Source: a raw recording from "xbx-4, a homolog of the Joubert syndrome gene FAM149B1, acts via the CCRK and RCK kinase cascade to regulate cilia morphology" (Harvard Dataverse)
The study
The authors film GFP-tagged XBX-4, the worm homolog of the Joubert syndrome protein FAM149B1, in sensory cilia of live wild-type and dyf-18 mutant worms. DYF-18 is the worm CCRK kinase. Movies were collected to make kymographs and measure particle velocities in AWA, amphid and phasmid cilia. All recordings are deposited, including those filed as not moving or discarded, so movement should not be assumed.

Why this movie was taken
It is one of the dyf-18(ok200) recordings of the AWA olfactory neuron, in the head. Grey is XBX-4::GFP, expressed from a gpa-4-derived AWA promoter (promoter and tag order inferred from the file name). Dendrites and tissue autofluorescence may also appear; no structures are labelled. Single plane, one channel (488 nm), 205 frames 0.301 s apart, 0 to 61.4 s; 512 x 512 px, 0.133 µm per pixel. No stimulus is recorded; age, immobilisation and orientation are unknown. Display: light smoothing, fixed contrast, gamma 0.66, no bleach correction; bright spots may clip. The stack was probably motion-aligned, so shifting black borders and whole-image jumps or rotations may be artefacts.

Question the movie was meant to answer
How is XBX-4::GFP distributed in AWA cilia of a dyf-18 mutant, and does any of it move along them; if so, in which direction and how fast?

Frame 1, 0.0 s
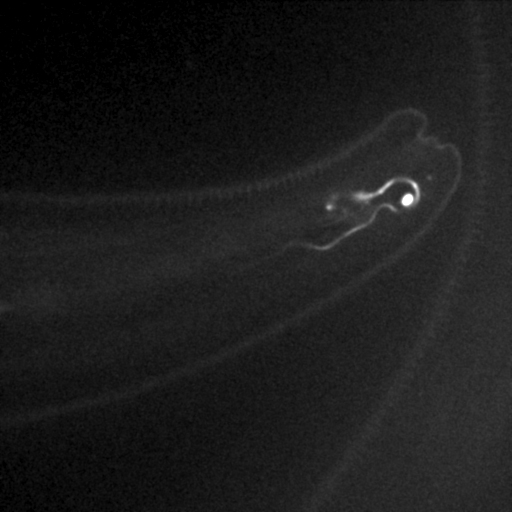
AWA is one of a bilateral pair of olfactory neurons whose dendrites run forward to the nose, each ending in a cilium that, in wild-type worms, fans into fine branches within the amphid sheath. Kinesin-2 motors carry intraflagellar transport (IFT) trains out along ciliary microtubules and dynein brings them back. In other work, CCRK activates MAK/ICK kinases (DYF-5 in worms), restraining cilium length and helping trains turn around at the tip, and FAM149B1 is linked to the same pathway. The experiment asks where XBX-4 goes, and whether it travels, without DYF-18.

In this mutant head, XBX-4::GFP is enriched along a smooth, hook-shaped process roughly 11 µm long, with an intense, probably clipped pool nearly 2 µm wide at its anterior end. A dimmer, thinner process runs back from beside this pool and fades posteriorly. No wild-type-like fan of branches is obvious, though one focal plane could miss them.

I see two readings: the thin process is a dendrite, the pool its ciliary base and the hook a cilium curling backward; or the pool is protein stranded at a cilium's distal tip, with the thin process belonging to another cilium. The cuticle outline is probably autofluorescence. A single frame shows accumulation, but not whether XBX-4 moves.

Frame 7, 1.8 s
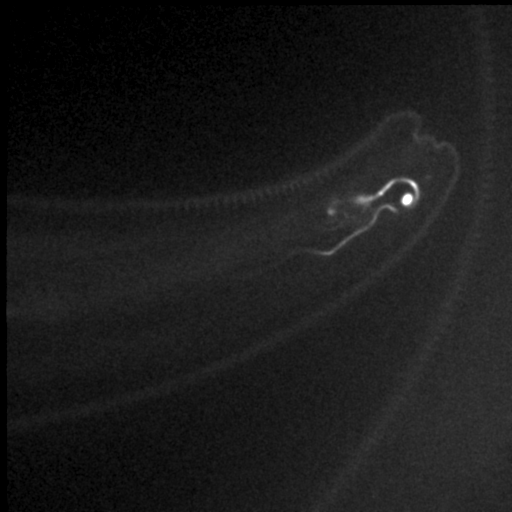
The tip of the head has drawn back slightly, carrying AWA's XBX-4 with it, and this is too short a time to identify transport. With the stack registered on the bright pool, the nose rim sits a little under 0.5 µm closer to it, while the bend in the thin process and the tissue farther back have come forward by about 0.7 to 1 µm. The registration border shifts with the rear tissue, so it is mainly the tip of the head that moved, shortening the front of the head a little, probably through a small muscle contraction in an incompletely immobilised worm.

The hook and pool keep their shape and remain strongly enriched, so most of this XBX-4 is held over two seconds, whether bound or confined. The spot behind the hook dims, which could simply be a tilt out of focus.

A small bright point now lies on the neck of the hook, but I cannot follow it as a travelling particle. Worm IFT typically runs at roughly 0.5 to 1 µm/s or a little faster, so a train could cover 1 to 2 µm here, about as much as the tissue itself shifted. Neither reading of base versus tip is favoured.

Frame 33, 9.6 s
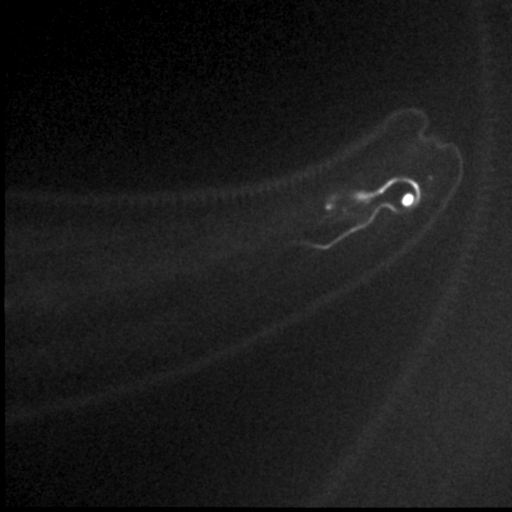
AWA holds most of its XBX-4 in place while small trains of it run along the thin process. Faint pulses, adding roughly a tenth to the local signal, start at the curved front end beside the pool and travel rearward at about 1.4 µm/s; several pass in these eight seconds, and no comparable traffic comes the other way. The one direction, the constant speed and the repeated departures suit motor-driven transport. Whether rearward means toward a tip or toward a cell body depends on which end is the base. A weaker drift toward the pool, near 0.6 µm/s, may run along the hook, but it is hard to separate from head movement.

The front of the head lengthens again, largely undoing the earlier shortening. Relative to the pool, the nose tip moves about 0.6 µm forward and the bend of the thin process shifts sideways by a little under 1 µm, probably as muscle relaxes.

The hook and pool keep their shape, although exchange within the clipped pool would be invisible. The point on the hook's neck is still roughly in place; a train would have travelled at least 4 µm, so this is more likely a held deposit or a fold. The spot behind the hook brightens again, consistent with refocusing.

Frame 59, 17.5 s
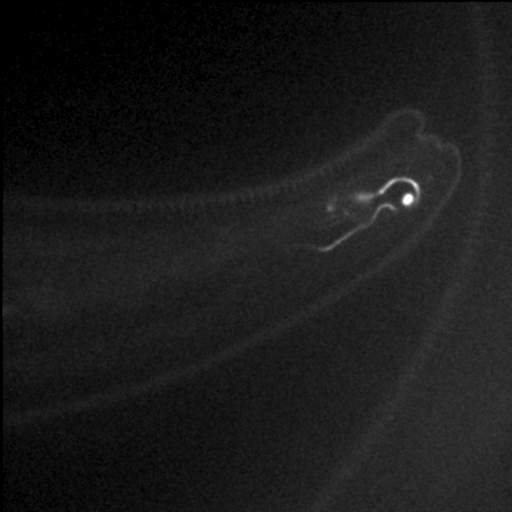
XBX-4 keeps travelling rearward along the thin process while the larger stores stay put. About three faint trains leave its curved front end between roughly 10.7 and 15 s and move back at about 1.3 to 1.6 µm/s, so the traffic is sustained. In the hook no direction stands out in this interval; its bright steady signal could hide trains this weak.

The hook and pool keep their shape, and the point on the hook's neck is still there at 17.5 s. That strengthens the case for a fixed deposit, or a fold in the membrane, over a moving particle. Pool and neck point are each some 15 to 20% dimmer than at 9.6 s, which bleaching and small focus changes could explain.

Behind the cilium, between about 11 and 12 s, the spot dims and blurs and then stays faint, while the thin process's faint posterior end becomes harder to see and its bend softens. The body wall also shifts by up to about 1 µm relative to the pool. A slight turn of the head, carrying these parts out of focus, probably explains this better than XBX-4 leaving them, because bleaching should not be so abrupt or local. So the process's visible end need not be its real end, and base versus tip remains open.

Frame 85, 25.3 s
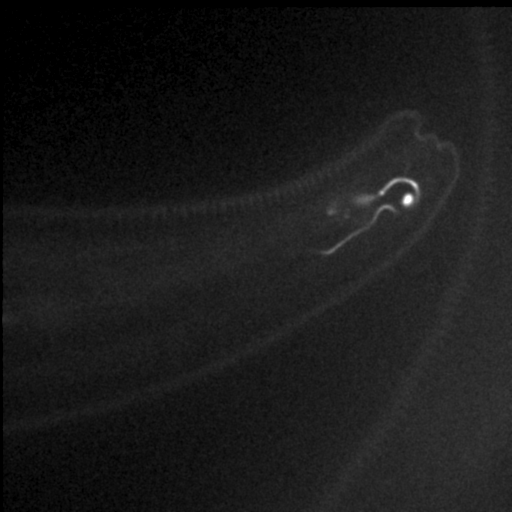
A clear XBX-4 train now runs along AWA's thin process. It leaves the curved front end beside the pool at about 18 s and moves rearward at roughly 1.4 to 1.5 µm/s, crossing the length of the process in about 7 s; at least two weaker ones follow. The larger XBX-4 stores do not move, and no traffic is clear in the hook here.

Between about 21.4 and 22.6 s the worm makes a small head movement: the tissue behind the hook swings by about 0.6 µm relative to the pool, and the body wall farther back by about 1 µm. The pool looks dimmer and softer at 22.6 s, but it largely recovers by 24.1 s, so brief defocus or motion blur explains this better than loss and refilling of XBX-4.

The point on the hook's neck survives the movement, so it is attached to the cell. It sits where the hook joins the blurred swelling behind it, which would suit a ciliary base at a dendrite ending, making the hook the cilium and the pool a distal accumulation. The trains' starting place beside the pool is compatible with the thin process being a distal continuation or branch, but also with a dendrite carrying XBX-4 away from a base. I lean toward the first reading, though out-of-plane connections could mislead.

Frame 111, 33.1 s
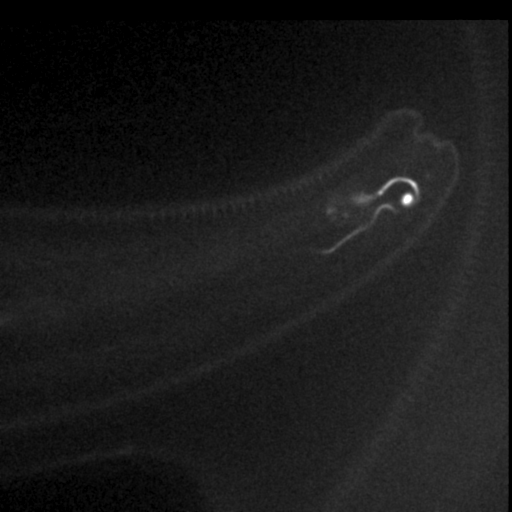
AWA now shows XBX-4 moving in both of its processes. Along the thin process, trains leave the front end at about 26.7 and 30.1 s and run rearward at about 1.4 µm/s. Along the hook, fainter pulses travel from the neck toward the pool at roughly 0.6 µm/s near the neck and nearer 1 µm/s closer to the pool. These hook speeds resemble anterograde IFT, so if the neck is the base, XBX-4 is being carried outward to the pool. Most of the protein nevertheless stays where it was.

The worm is probably being carried or nudged. The registration border grows as if the head had drifted by nearly 2 µm, mostly between about 26.5 and 30.4 s, but the parts of the head keep their spacing, so this drift does not make the pulses. A dark, rounded region also enters beside the body from 28 s, lying outside this head; it could be a neighbouring body or a bubble.

The hook, pool, thin process and neck point keep their shapes. The swelling and spots behind the hook are slightly fainter at 33.1 s, which slight defocus or bleaching could explain. Traffic toward the pool mildly favours the tip reading, since a base would be receiving only returning trains.

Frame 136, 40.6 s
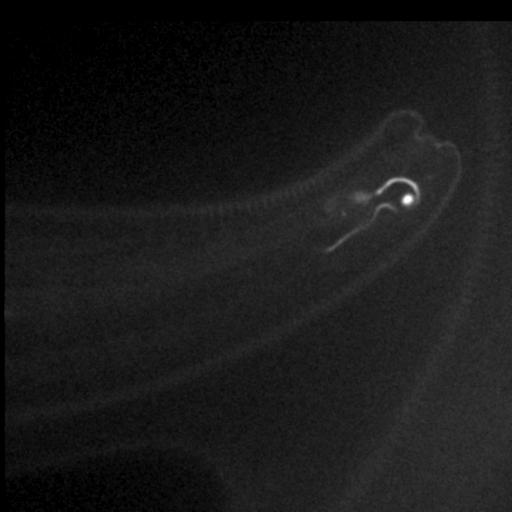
AWA keeps its XBX-4 traffic running while the worm draws its head back slightly, mostly between 39.4 and 40.6 s. Several faint trains, leaving the front of the thin process between about 33 and 38 s, move rearward at about 1.4 µm/s, and weaker pulses continue along the hook toward the pool. No return traffic stands out in either. The flow therefore persists while the large stores stay fixed.

The registration border swaps sides, as if the head had retreated by about 1 µm, and the striated outline beyond the nose, probably a neighbouring worm's cuticle, separates from the head by a little under 1 µm. Within the head, the posterior tissue shifts by roughly 0.5 to 1 µm relative to the pool and the nose tip by much less, so the animal also bends or turns a little.

That motion probably explains why the larger spot behind the hook blurs while a small one nearby stays distinct, and why the thin process's posterior end fades. The same kind of abrupt, local dimming came with movement at 11 to 12 s, so XBX-4 loss is not needed. The hook, pool and neck point keep their shape and nearly their brightness. Base versus tip gains no new kind of evidence.

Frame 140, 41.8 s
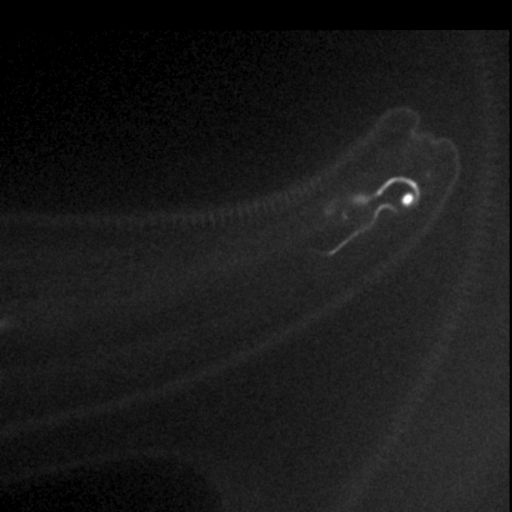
The worm swings its head back forward and sideways, reversing the retreat seen by 40.6 s, while AWA goes on carrying XBX-4 along the thin process. One or two faint trains start rearward from its front end at about 41 s, at about 1.4 µm/s, and the larger XBX-4 stores stay in place. The body wall farther back shifts by about 1 µm relative to the pool, with the nose tip leaning about 0.5 µm the other way. The registration border changes by a similar amount, so the rear tissue nearly kept its place in the mount while the head moved. That suits a bend driven by the worm's own muscles better than drift of the whole mount.

The spots behind the hook sharpen and the thin process's faint posterior kink reappears, which supports defocus, not XBX-4 loss, at 40.6 s. A diffuse patch about 54 µm behind the cilium becomes clearer at the field's edge, probably carried into view; AWA signal or autofluorescence could produce it.

Hook, pool and neck point persist. The interval is too short, and the head too mobile, to judge traffic in the hook.

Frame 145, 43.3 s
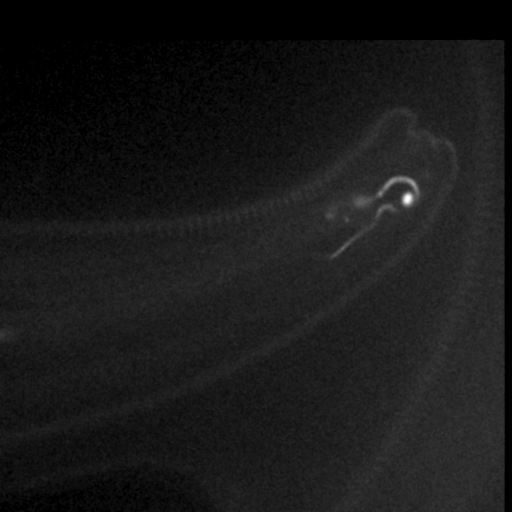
The worm keeps bending its head in the direction begun in the last interval, now smoothly, at close to 1 µm/s, while AWA's main XBX-4 stores stay where they were. The posterior body wall and the diffuse patch far behind the cilium shift by about 1 to 1.5 µm relative to the pool, and the registration border shifts by a similar amount. The rear tissue therefore nearly holds its place in the mount while the head swings. Displacement shrinks toward the cilium, with the rear end of the thin process moving about 0.5 µm, as expected of a bend probably driven by muscle.

XBX-4 trains still run rearward along the thin process at about 1.4 µm/s, one of them starting near 42.6 s. They cross several micrometres while the process itself moves sideways by far less, so bending does not create them.

The spots behind the hook trade sharpness: the rear one looks more compact and the small one fainter, probably through a slight tilt. The hook, pool and neck point move only slightly and stay bright. Traffic in the hook cannot be judged in so short a moving interval, and tip versus base gains nothing new.

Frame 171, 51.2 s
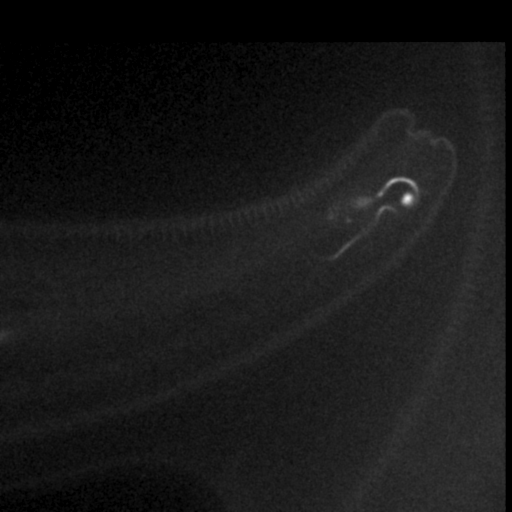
The worm swings its head out and back, so the bending is a reversible fluctuation, and AWA's XBX-4 traffic becomes harder to read through it. Rearward flow along the thin process is still detectable at about 1.4 µm/s, with one clear train leaving its front end at about 50.4 s, but fewer trains stand out than before. Weak pulses toward the pool may continue in the hook. The apparent lull probably reflects movement and focus more than a stop in transport.

After a slight move the other way at 44.5 to 46.0 s, the diffuse patch far behind the cilium shifts about 1.6 µm relative to the pool by 47.3 s. Roughly two-thirds of that is undone by 48.5 s, and by 51.2 s the net change is only 0.1 to 0.2 µm. The registration border moves with the patch, so the head probably swings by muscle action while the rear tissue stays nearly still.

The pool and the swelling behind the hook brighten at 47.3 s and fade afterward. Because this follows head posture, refocusing explains it better than XBX-4 arriving and leaving, though bleaching may add to the late dimming. The two spots behind the hook trade sharpness again. The hook and neck point persist; tip versus base remains open.

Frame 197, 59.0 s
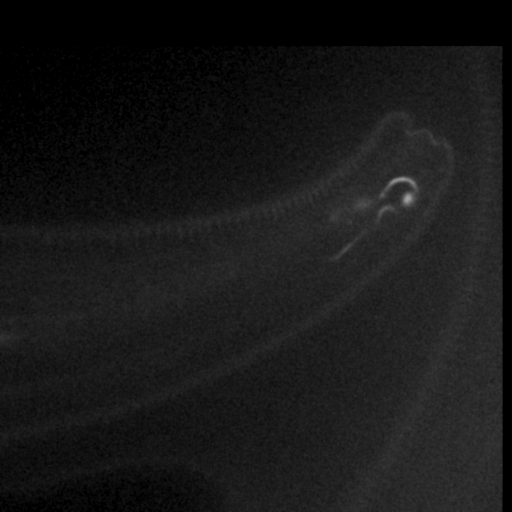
AWA still carries XBX-4 rearward along the thin process; what changes is how the head sits in the focal plane. A train that left the front end at about 50.4 s crosses the process, and rearward flow at about 1.4 µm/s outweighs the reverse through the interval. No direction stands out in the hook.

Hook, pool and thin process change little until 56.3 s apart from slow dimming. By 57.8 s the pool is softer and dimmer, the spots behind the hook blur, and the nose rim has drawn about 0.5 µm closer to the pool. Both body walls farther back shift the same way by about 0.5 to 0.8 µm, then partly return by 59.0 s, so the head bends slightly and its outline does not narrow. A small bend with tilt or axial shift explains the blurring better than XBX-4 leaving the cilium, although bleaching adds to the dimming.

The thin process also fades between its curved front and straight rear part, probably because that stretch lies at another depth, so gaps in it are weak evidence about what connects to what. The neck point is fainter but unmoved, while trains have crossed many micrometres, so it is fixed.

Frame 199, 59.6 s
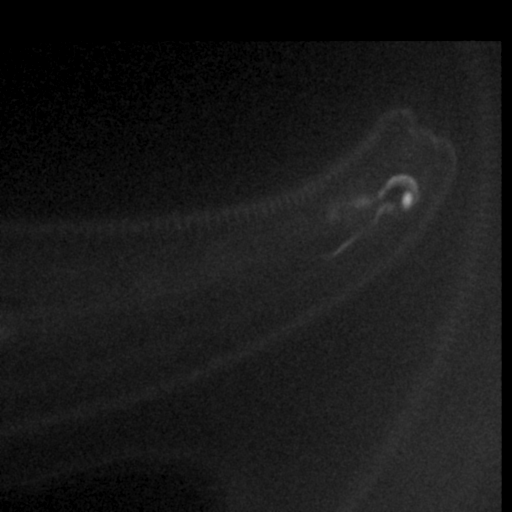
The worm makes a quick head movement, and AWA's XBX-4 is carried along with it instead of spreading within the cilium. Almost nothing changes until 59.3 s. Then, within one 0.3 s frame, both body walls and the diffuse patch far behind the cilium shift about 0.7 to 0.8 µm the same way relative to the pool. The nose rim draws about 0.25 µm away from it, continuing to undo its earlier approach. At roughly 2.5 µm/s this resembles a muscle twitch, faster than the 1 µm/s swing seen earlier.

The hook broadens and dims, the pool stretches into an oval, and the curved front of the thin process and the lips' outline soften, while the straight rear part stays sharp. Motion during the exposure, perhaps with some tilt, explains this better than swelling or XBX-4 spreading through the cilium in 0.3 s. The neck point is lost in the blur. No train can be judged in this interval, and tip versus base gains nothing.

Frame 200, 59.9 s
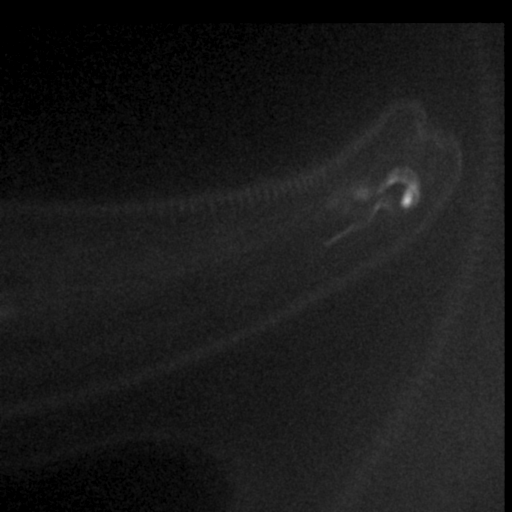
The head swing that began in the last frame speeds up, so the earlier "twitch" now looks like the start of a larger bend. In 0.3 s the rear body walls and diffuse patch shift about 2.6 µm relative to AWA's pool, or nearly 9 µm/s. The registration border shifts about 2.4 µm the same way, so the rear tissue again nearly holds its place while the head swings, probably by muscle contraction.

The displacement falls to about 1.7 µm at the thin process's rear end. The nose rim pulls about 1 µm farther from the pool, so the front does not move as one rigid piece; a slight roll or tissue deformation could explain that.

The hook is broad and the pool drawn out along it. Motion blur and tilt remain likelier than XBX-4 spreading or a cilium swelling this fast, though tilt could also expose some of its real width. XBX-4 stays concentrated in the same structures, but transport cannot be judged here.

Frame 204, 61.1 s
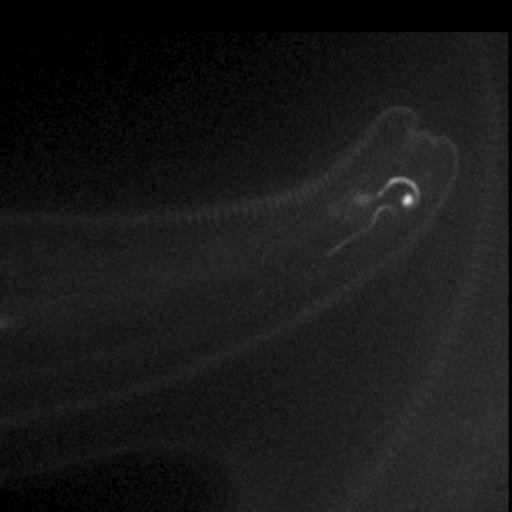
AWA's XBX-4 never spread: the hook is a thin line again and the pool round and compact by 60.2 s, one frame after both looked swollen. The pool is also brighter at 60.2 to 60.5 s than at 59.0 s, so part of its earlier dimming was focus and not lost protein. The neck point reappears faintly in its old place, so motion or tilt blurred a stable structure.

The worm's head keeps swinging, unevenly. Relative to the pool, the far-rear tissue shifts about 0.9 µm more, pauses until 60.5 s, then moves about 2 µm the opposite way by 61.1 s. The registration border follows, so the rear tissue again nearly keeps its place, probably while head muscles contract or relax. At 60.8 s the crests of the hook and thin process broaden, while parts lying more along the swing stay narrower, as motion during the exposure would produce.

The thin process is now continuous from rear to curved front, so its earlier fading was optical. A dark gap before the pool persists, so whether the two connect out of plane stays unresolved. With this much movement the trains seen earlier in the thin process cannot be judged.

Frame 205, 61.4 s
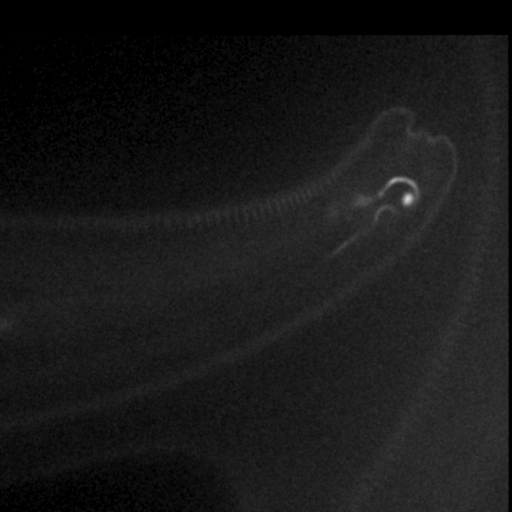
The worm's head swing slows, and AWA's main XBX-4 stores end the recording where they began. The far-rear patch and rear body wall shift only about 0.4 to 0.5 µm relative to the pool, near 1.5 µm/s, about half the pace before 61.1 s. The registration border shifts about as much. The lips also become more sharply scalloped and the cuticle striations stand out farther back, so the head has probably rolled or tilted slightly. The thin process fades again between its curved front and straight rear only 0.3 s after looking continuous, which supports an optical cause.

Over the minute, XBX-4 in this dyf-18 mutant was both held and transported. Faint trains ran rearward along the thin process at about 1.4 µm/s in every steady period, and weaker pulses went toward the pool along the hook at roughly 0.6 to 1 µm/s, clearest between 25 and 41 s. No return traffic stood out. The thin process and pool have lost nearly half their signal and the neck point about two-thirds, with tissue background almost unchanged, so bleaching and focus, perhaps with some loss, dim the label. The pool is more likely a distal accumulation than a base, but that is unproven, and this movie alone cannot assign the pattern to loss of DYF-18.

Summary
AWA senses odours through a cilium at its dendrite tip, built and maintained by IFT. In other work, CCRK kinases such as DYF-18 restrain cilium length, and losing CCRK in mammalian cells makes IFT proteins pile up at bulged ciliary tips [PMC9391949, PMC8500422]. In this dyf-18 mutant, XBX-4::GFP fills a hook about 11 µm long, with an intense pool nearly 2 µm wide at its anterior end, beside a thinner, dimmer process. This arrangement lasts from 0.0 to 61.4 s, including a fixed point on the hook's neck.

Against these stores, faint XBX-4 trains move. Along the thin process they start beside the pool and run rearward at about 1.4 µm/s throughout the steady parts of the movie; along the hook, weaker pulses go toward the pool. The worm moves too: its head shortens and re-extends by 9.6 s, bends reversibly at 41.8–48.5 s, and swings rapidly at 59.6–61.4 s. The hook and pool look swollen at 59.6–59.9 s but compact by 60.2 s, so blur or tilt explains that. Pool and thin process lose nearly half their signal and the neck point about two-thirds; bleaching and focus probably dominate, although some protein loss cannot be excluded.

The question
Distribution: XBX-4 lies along the hook, is strongly concentrated in the pool, and is weaker in the thin process (0.0, 25.3, 41.8 and 61.4 s).

Movement: yes. In the thin process, trains adding roughly a tenth to the local signal travel rearward at about 1.4 µm/s (most 1.3–1.6), often a few seconds apart; a good example leaves the front end at 18 s. No comparable forward traffic is resolved. In the hook, pulses move from neck to pool at about 0.6 µm/s near the neck and up to about 1 µm/s nearer the pool, clearest at 25–41 s; confidence is moderate, because bright static signal and head motion interfere. If the neck is the base, the hook traffic is anterograde, and the pool is more likely a distal accumulation than a base. Whether rearward in the thin process means anterograde depends on whether it is a distal continuation, another cilium or a dendrite; no marker settles this. Another recording of the same mutant shows outward trains along a curled cilium at only 0.3–0.4 µm/s, so speed varies. Two wild-type recordings gave no traffic I could resolve, so no effect of DYF-18 loss on speed can be claimed.

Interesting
First, trains run faster in the thin process than in the hook. In amphid channel cilia, kinesin-II and OSM-3 move trains together in the middle segment and OSM-3 alone moves them faster distally [PMC3555962]. The thin process could therefore be a distal, OSM-3-driven part of one elongated, recurved cilium, although AWA lacks clearly demarcated segments [PMC9391949] and dynein could also give such a speed. Confidence is low. Imaging XBX-4 with OSM-3, KAP-1 and a base marker, in z-stacks, would test this.

Second, traffic appears one-way in both processes while the pool stays large. XBX-4 may ride trains outward and return by diffusion or in trains too weak to see, or be retained in the pool. Confidence is moderate for the one-way flow, low for its cause. FRAP of the pool and a dual-colour movie with an IFT marker, in mutant and DYF-18-rescued worms, would distinguish these.

Third, the neck point survives head movements where the hook meets the swelling. It could mark a ciliary base or transition zone, or a membrane fold. Confidence is high that it is fixed, low in its identity. Colocalisation with HYLS-1 and MKS-5, plus a membrane marker, would distinguish these.

